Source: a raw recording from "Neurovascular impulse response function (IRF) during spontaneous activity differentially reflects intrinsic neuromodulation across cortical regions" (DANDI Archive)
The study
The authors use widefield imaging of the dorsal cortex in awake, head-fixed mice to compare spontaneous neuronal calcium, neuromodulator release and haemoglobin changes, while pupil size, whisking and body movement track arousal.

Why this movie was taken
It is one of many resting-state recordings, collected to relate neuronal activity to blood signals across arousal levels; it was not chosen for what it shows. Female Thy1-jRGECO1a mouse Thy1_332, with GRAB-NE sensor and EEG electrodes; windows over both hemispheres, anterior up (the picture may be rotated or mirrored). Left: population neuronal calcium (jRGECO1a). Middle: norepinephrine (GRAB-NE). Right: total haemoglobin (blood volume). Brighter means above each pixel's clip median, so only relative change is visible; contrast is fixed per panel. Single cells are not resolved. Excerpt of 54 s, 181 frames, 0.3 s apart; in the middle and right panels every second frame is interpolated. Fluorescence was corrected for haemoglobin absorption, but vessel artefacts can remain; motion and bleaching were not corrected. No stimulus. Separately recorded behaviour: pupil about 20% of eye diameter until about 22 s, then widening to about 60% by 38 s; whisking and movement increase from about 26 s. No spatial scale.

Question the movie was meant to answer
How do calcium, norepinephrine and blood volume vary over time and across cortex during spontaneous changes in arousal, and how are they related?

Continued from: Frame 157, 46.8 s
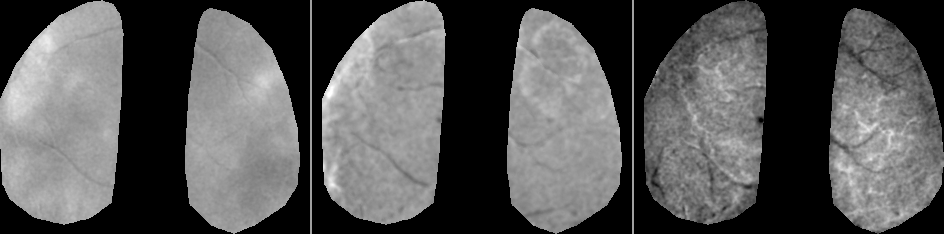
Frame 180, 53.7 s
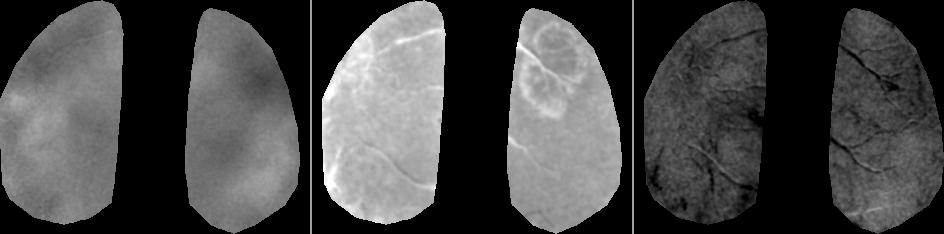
Cortical vessels settle into a mostly emptied state, and excitatory activity reverses this only briefly. Blood volume drains from 47.4 to 48.0 s, lingering posteriorly in one hemisphere, and remains low at 50.4 s. jRGECO1a calcium, low at 48.0 to 49.2 s, then surges through central cortex on both sides at 50.1 to 50.4 s. By 51.0 s medial blood volume has risen by about 1.1 µM in one hemisphere and 0.8 µM in the other, which starts lower and so barely looks filled. Delayed coupling therefore probably survives on both sides. A second broad activation at 51.6 s brings no refill, and from 52.2 to 53.7 s both hemispheres are depleted and the refilled branches are dark again.

GRAB-NE stays between about 1.5 and 4%, bright at 50.4 and 52.8 s and dipping at 51.0 s during the refill. Sustained norepinephrine release is a plausible cause of the low blood volume, although the fast opposed swings may be partly optical. Oblique vessels switching between dark and bright-edged suggest continuing motion.

The activity fades by 52.5 s, and posterolateral patches are active on both sides at 53.7 s while one anterolateral area falls quiet. Regional alternation persists after arousal, but with less than half the contrast it had at low arousal.

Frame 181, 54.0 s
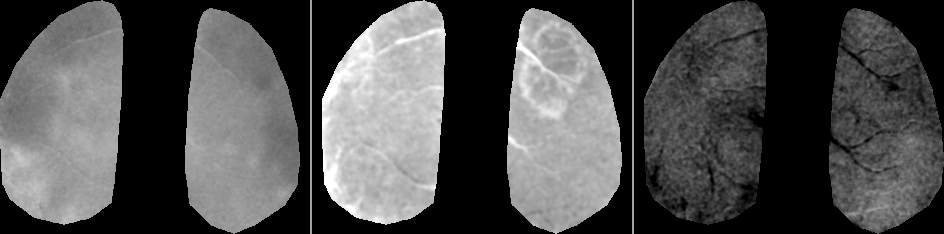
Excitatory populations reorganise within 0.3 s while blood volume barely moves. jRGECO1a calcium rises moderately across medial and central cortex in both hemispheres, as the lateral territories active at 53.7 s fall quiet on both sides. In one hemisphere, a posterolateral patch behind the newly quiet zone bursts, with no equally strong counterpart opposite. This looks like regional switching within an aroused cortex whose contrasts have softened, perhaps through local circuits combined with shared thalamic or callosal drive. Faint oblique vessel lines in the calcium signal suggest some residual absorption or motion, but cannot explain the broad patches.

Blood volume stays low, with branching vessels still dark, so the emptied state persists; the clip ends before any delayed dilation could appear. GRAB-NE is high and still edging up, consistent with sustained norepinephrine release favouring constriction, though part of its brightness may be optical. Across the clip, fast regional activity survives arousal at reduced contrast. Local filling still tends to follow local activity by about a second, but the overall level of blood volume no longer follows the overall level of activity.

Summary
Excitatory neurons drive cortical blood volume up, probably by dilating arterioles, while locus coeruleus norepinephrine, released broadly, can constrict them. At low arousal (0 to about 22 s), excitatory populations switched between regions within 0.3 to 1.5 s, often in both hemispheres. GRAB-NE stayed low, swinging by 1 to 2% without a lasting rise, and blood volume often refilled active territories 0.6 to 1.5 s later, as after the surges at 5.7, 9.6 and 13.8 s. Around movement onset a long surge began (about 25 to 29 s) with strong bilateral dilation by 27.6 s. GRAB-NE climbed from about 25 s, stepped up at 28.2 s and reached a plateau about 5% above its early level, following the pupil. Cortical activity also changed state: mean calcium rose by about 4% and stayed raised, and regional contrast halved. From about 28 s the overall blood volume no longer followed overall activity: it drained during the surge, and the 35.4 s activation brought no comparable refill. Abrupt refilling at 39.6 s probably included a pressure or motion component. Neurons surged again at 45.9 and 50.4 s, each followed by brief refilling. By 53.7 to 54.0 s, GRAB-NE was high and blood volume low.

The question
The movie answers this partly. Calcium varies fast and regionally on top of a slow rise with arousal. Norepinephrine varies mostly as one cortex-wide signal. Blood volume combines a local and a global part. Locally, after removing each moment's cortical average, filling follows calcium by about 0.9 to 1.2 s at both low and high arousal (correlation 0.5, then 0.36) with similar gain, and two other recordings of this mouse show the same. Globally, the calcium relation is positive early (0.6) and lost or slightly negative late. In other work, the global blood signal in awake mice also tracks pupil (PMC4922613), and sleep brings large blood-volume increases over waking (PMC7758068). GRAB-NE and blood volume are opposed slowly across arousal and in fast swings, but the fast swings coincide within 0.6 s, which fits a shared cause better than release followed by constriction. Noradrenergic constriction remains plausible but unproven. In a mouse with a norepinephrine-insensitive sensor, fluorescence depended little on blood volume (about -0.2% per µM) but still rose with the pupil, by 0.08% per percent of eye diameter against 0.11 here. Some of the sensor's rise may therefore not be norepinephrine, and one control mouse and one transition cannot settle how much.

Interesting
1. At low arousal, blood volume changed about 1.5 times more per unit calcium in one hemisphere than in the other, as at 9.6, 10.8 and 20.1 s. Arteriolar tone or reactivity may differ, or the windows may. Moderate confidence in the difference, low in its cause. Compare vascular responses to matched bilateral whisker stimulation, and measure arteriole diameters by two-photon imaging.

2. An anterior loop in one hemisphere varies more strongly with GRAB-NE than its surroundings, dark at 21.3 s and bright at 39.0 and 54.0 s, and has no blood-volume counterpart. It recurs in two other recordings of this mouse, so it is a fixed structure: dural vessels, sensor-rich tissue or tissue near an electrode. Its contrast depends on blood volume as well as on the surrounding sensor signal, and large vessels stand out similarly with the insensitive sensor, so an optical effect is likely. High confidence that it recurs, low in its identity. Check histology and image it with the insensitive sensor.

3. Regional calcium contrast halved with arousal (median spatial spread 2.1% before 22 s, 1.1% after 28 s), briefly returning at the 45.9 s surge, while mean calcium rose. Norepinephrine is known to desynchronise cortex (PMC10089924), but other arousal systems and movement could do the same. High confidence in the change here, low in its cause. Relate contrast to EEG delta power over many transitions, then silence the locus coeruleus.

